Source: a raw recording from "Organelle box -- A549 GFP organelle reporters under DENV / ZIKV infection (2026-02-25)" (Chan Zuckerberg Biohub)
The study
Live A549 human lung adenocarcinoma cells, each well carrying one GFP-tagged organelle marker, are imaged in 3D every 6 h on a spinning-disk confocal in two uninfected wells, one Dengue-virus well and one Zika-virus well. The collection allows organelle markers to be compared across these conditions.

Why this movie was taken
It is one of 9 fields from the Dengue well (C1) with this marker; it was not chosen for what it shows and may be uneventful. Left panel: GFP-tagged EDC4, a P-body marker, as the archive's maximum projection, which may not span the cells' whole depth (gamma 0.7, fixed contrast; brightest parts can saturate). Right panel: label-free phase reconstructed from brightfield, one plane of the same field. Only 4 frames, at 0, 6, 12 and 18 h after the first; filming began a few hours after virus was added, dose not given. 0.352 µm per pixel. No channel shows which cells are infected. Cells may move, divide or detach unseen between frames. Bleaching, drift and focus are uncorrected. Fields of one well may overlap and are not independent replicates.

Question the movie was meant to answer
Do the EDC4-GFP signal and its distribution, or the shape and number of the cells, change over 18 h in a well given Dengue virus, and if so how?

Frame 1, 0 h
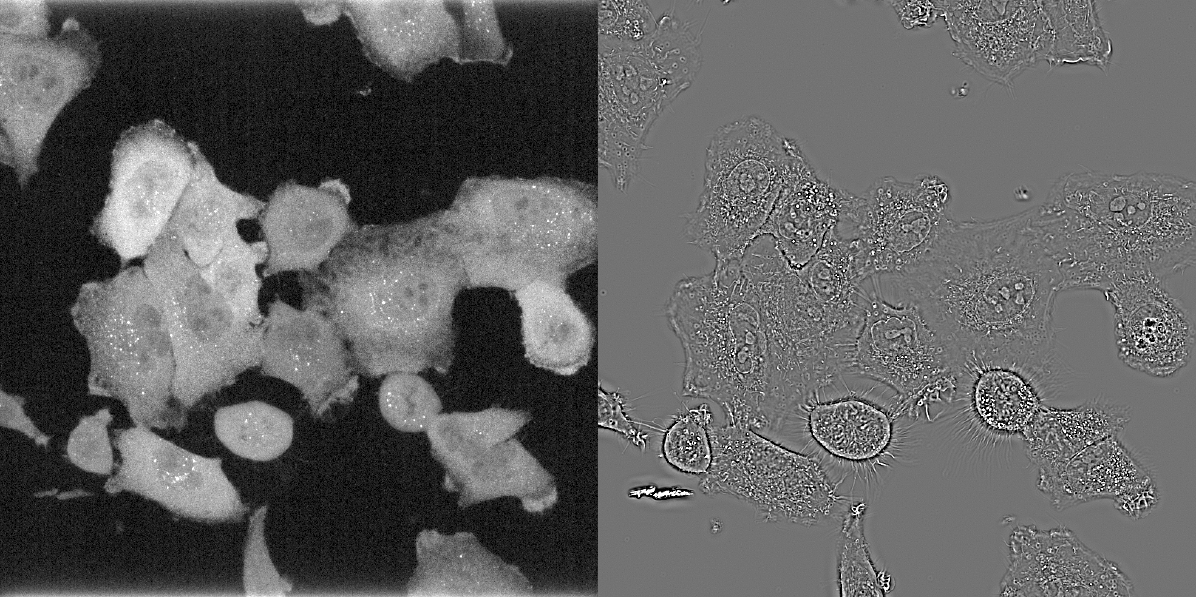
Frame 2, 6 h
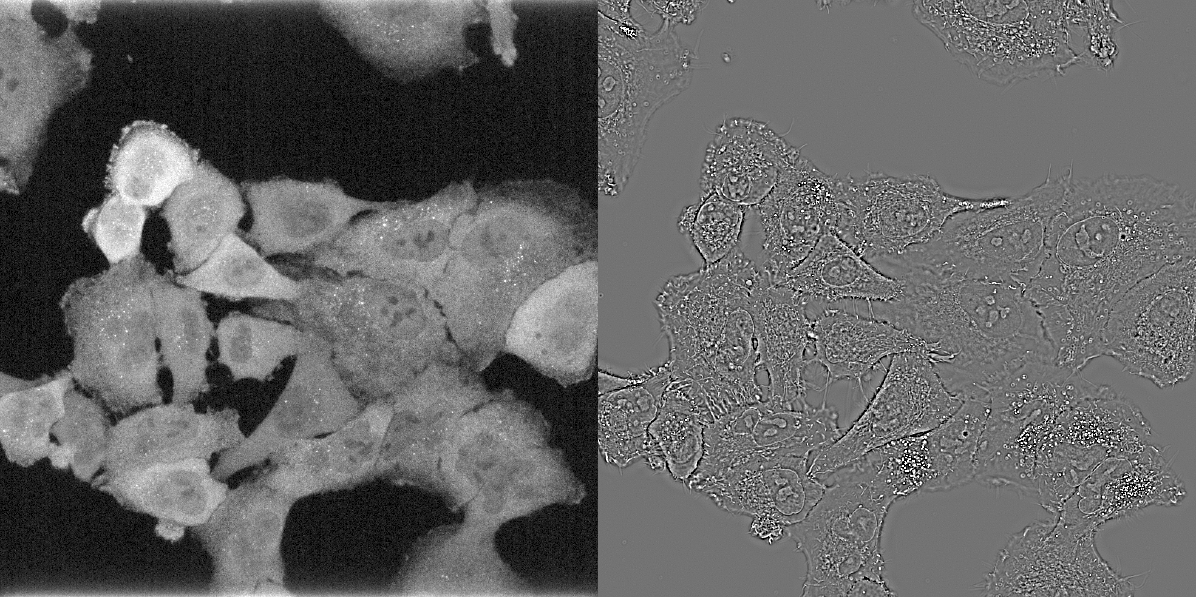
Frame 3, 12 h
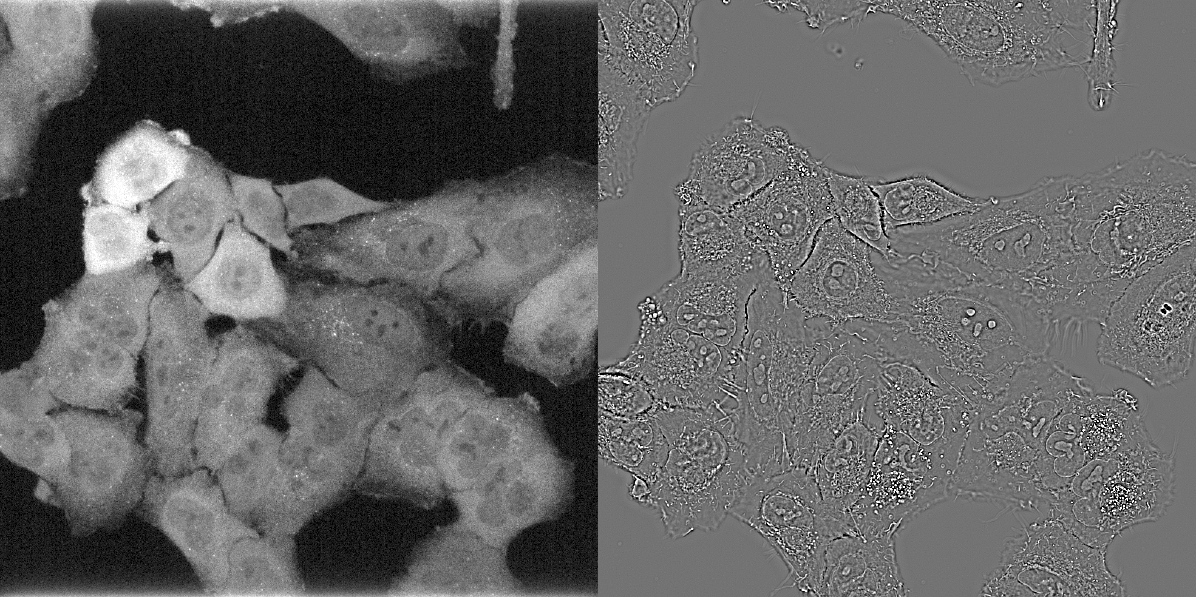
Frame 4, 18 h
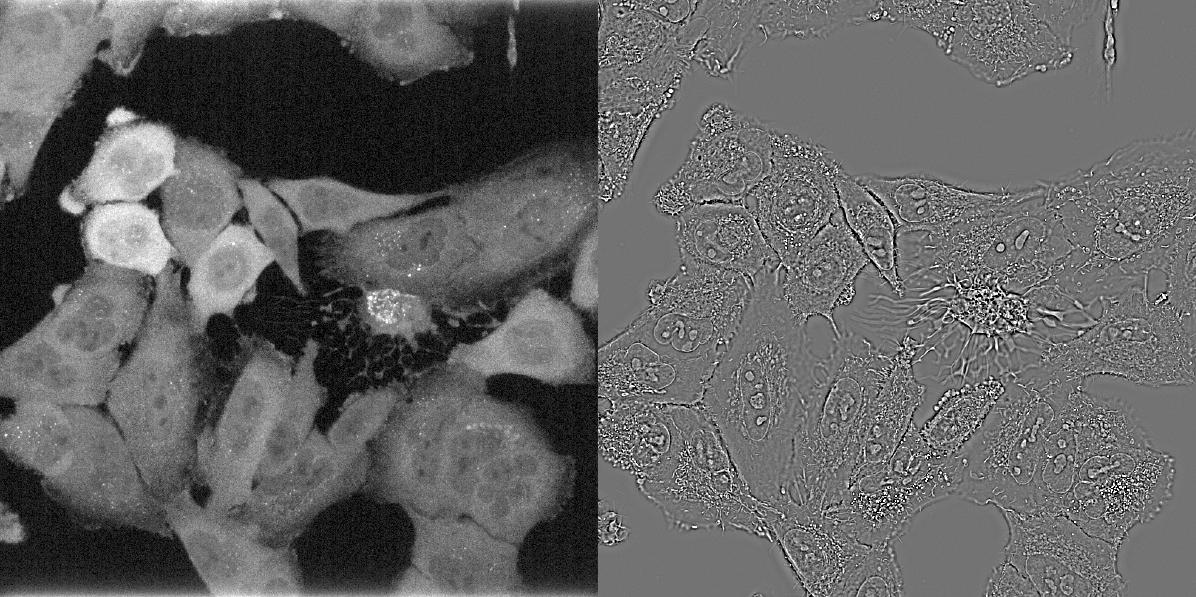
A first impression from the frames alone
EDC4 puncta become crowded, larger and brighter in one half of a collapsing cell. Frames: the cell is flat at 12 h with a clear juxtanuclear EDC4 cluster. At 18 h its body is a small ragged mass, and one half is packed with the brightest puncta in the movie while the other half is much more diffuse. Inference: a maximum projection does not add the brightness of stacked puncta, so crowding alone should not make each one brighter. P-bodies may have grown or merged under stress, cytosolic EDC4 may have been concentrated by volume loss, or EDC4 may be aggregating in a dying cell. The polarity is unexplained; the nucleus may fill the other half. The link to Dengue is unknown.

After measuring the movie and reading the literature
Crowded RNA-granule spots in one collapsing cell
One cell in the Dengue well shrank to under a third of its area between 12 and 18 h and its RNA-granule marker became a crowded bright cluster on the side where the spots already sat; crowding with blur explains most of it, and growth or fusion of the granules is not shown.

Said first: the tests that would decide mechanism (z-stack, cell volume, a death dye, a second P-body marker, a marker-free channel, viral antigen) cannot be run here. This is 1 cell over one 6 h gap.

A large flat cell in the island carries EDC4-GFP spots left of its nucleus until 12 h. By 18 h it is a ragged body of about 390 µm², from about 1430, with retraction fibres left behind; its left part is packed with bright, partly net-like signal and its right part is smooth. Collapse, crowding and one-sidedness are seen. Density is about twice that of the 12 h cluster.

'Larger and brighter' is weaker. Over the whole bright disc, median flux rises from 197 to 417, but spots at the body's edge inflate this. Inside the body, flux is 260-298, excess 28-31 against 23, and width is moderately raised. The brightest spots stand no higher above their floor than at 12 h (40 and 39); the floor rose instead. Other cells of the frame did not brighten.

The reader argued that a maximum projection cannot brighten stacked spots. Under a pure maximum rule that is right, and 12 h spots so packed fall short. Spots closer than the blur do add, however, and packing the 0 h spots with overlap gives excess 26 and flux 232 (up to 349), which covers the interior spots. Total spot flux still exceeds the simulations, so some condensation, fusion or recovered out-of-focus signal is possible. The projection, which may miss depth, and saturation could produce part of the effect.

The polarity is largely accounted for: the spots were left of the nucleus before collapse and are on the left after. That the nucleus fills the dim half is inferred.

Specificity is weak. One of 4 bodies measured in ZIKV_7 has bright clumps; 3 do not, nor does a granular body in DENV_8. The 3 uninfected movies have no fully collapsed cell, so the control is untested, but healthy uninfected cells have stronger clusters. Two rounded cells in this field have few spots, though one matches the excess. Autofluorescence is not excluded: GFP follows phase contrast in two ZIKV bodies but no more in the cluster than in the smooth half. Nothing ties the event to Dengue.

The record reports no result. The nearest paper opened describes DCP1A condensates under imposed volume loss (PMC12262303). What is left as new is one live example of EDC4 spots crowding as a cell collapses, of low interest.

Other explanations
1. New EDC4 condensation or fusion of bodies under volume loss (about 12% as the main cause). For: spots somewhat broader (0.48-0.54 against 0.34) and summed spot flux above every crowding simulation per unit area. Against: interior median spots lie within the simulated overlap range; volume unmeasured; touching and fused spots cannot be told apart at 0.352 µm/px.
2. Projection or focus change (about 8% as the main cause, probably contributing). For: a taller cell, a projection that may miss depth, and 12 h spots that could be under-recorded (0 h has twice as many). Against: sharp and smooth halves in one frame; other cells unchanged.
3. Autofluorescence, or organelles excluding cytosolic GFP to leave a net (about 7%). For: net-like texture; in ZIKV bodies brightness follows phase contrast magnitude (0.60 and 0.41), showing the test can detect a link. Against: the cluster gives 0.29-0.31, no more than the dim half (0.33-0.34). Not excluded.
4. Dengue-specific P-body remodelling (about 3%): infection of this cell is unknown and nothing measured ties it to virus.
Simple rounding does not suffice: two rounded cells in this field at 0 h have 8 and 5 spots, flux 226 and 143. Against a clean separation, the first has median excess 30, like the cluster interior.

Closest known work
Nearest opened: PMC12262303 (passages read). DCP1A condensates form rapidly when hyperosmotic shock compresses cell volume and are tethered to the ER. Same: a P-body protein and volume loss. Differs: DCP1A, imposed osmotic shock, no collapsing cell or one-sided cluster in the passages read. It cites Jalihal 2020 (PMC7502480), which could not be opened.
PMC7370233 (passages read): RNA viruses such as NDV and EMCV gather XRN1 and DCP1a into aggregates at replication complexes. Same: decapping factors cluster in infection. Differs: other viruses, not EDC4, not a consequence of cell collapse.
PMC5309953 (passages read): in Dengue-infected A549 cells XRN1 and IRAV move to the replication complex. Same: cell line and virus. Differs: confocal of stained cells, no EDC4 result or collapse in the passages read.
PMC9987799 (abstract only): EDC4 interactions in P-body assembly.
Left as new: only a single live example of EDC4 spots crowding as a cell collapses.

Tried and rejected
Withdrawn from my first draft: 'twice the flux' holds only with edge spots; inside the body it is about 1.3-1.5x.
Corrected: the a check value for the 0 h rounded cell was mislocated (region median 6, mostly background); re-measured in a check. The a check spot floor also included background, so its observed excess of 50 is not used.
Rejected: pure maximum-rule crowding of the 12 h spots as a full account.
Rejected: frame-wide exposure, drift or focus change as a full account, since other cells did not brighten.
Rejected: perinuclear EDC4 clustering as virus-specific; uninfected1_0 at 0 h has a healthy flat cell with a cluster of 29 spots, median excess 43, stronger than the 18 h body.
Crowding is not unique: a blebbed ZIKV_7 body has density 17.7 per 100 µm² with weak spots.
Spiky cell in uninfected2_1 at 12 h checked as a possible uninfected collapse: not one; intact, 1 spot.

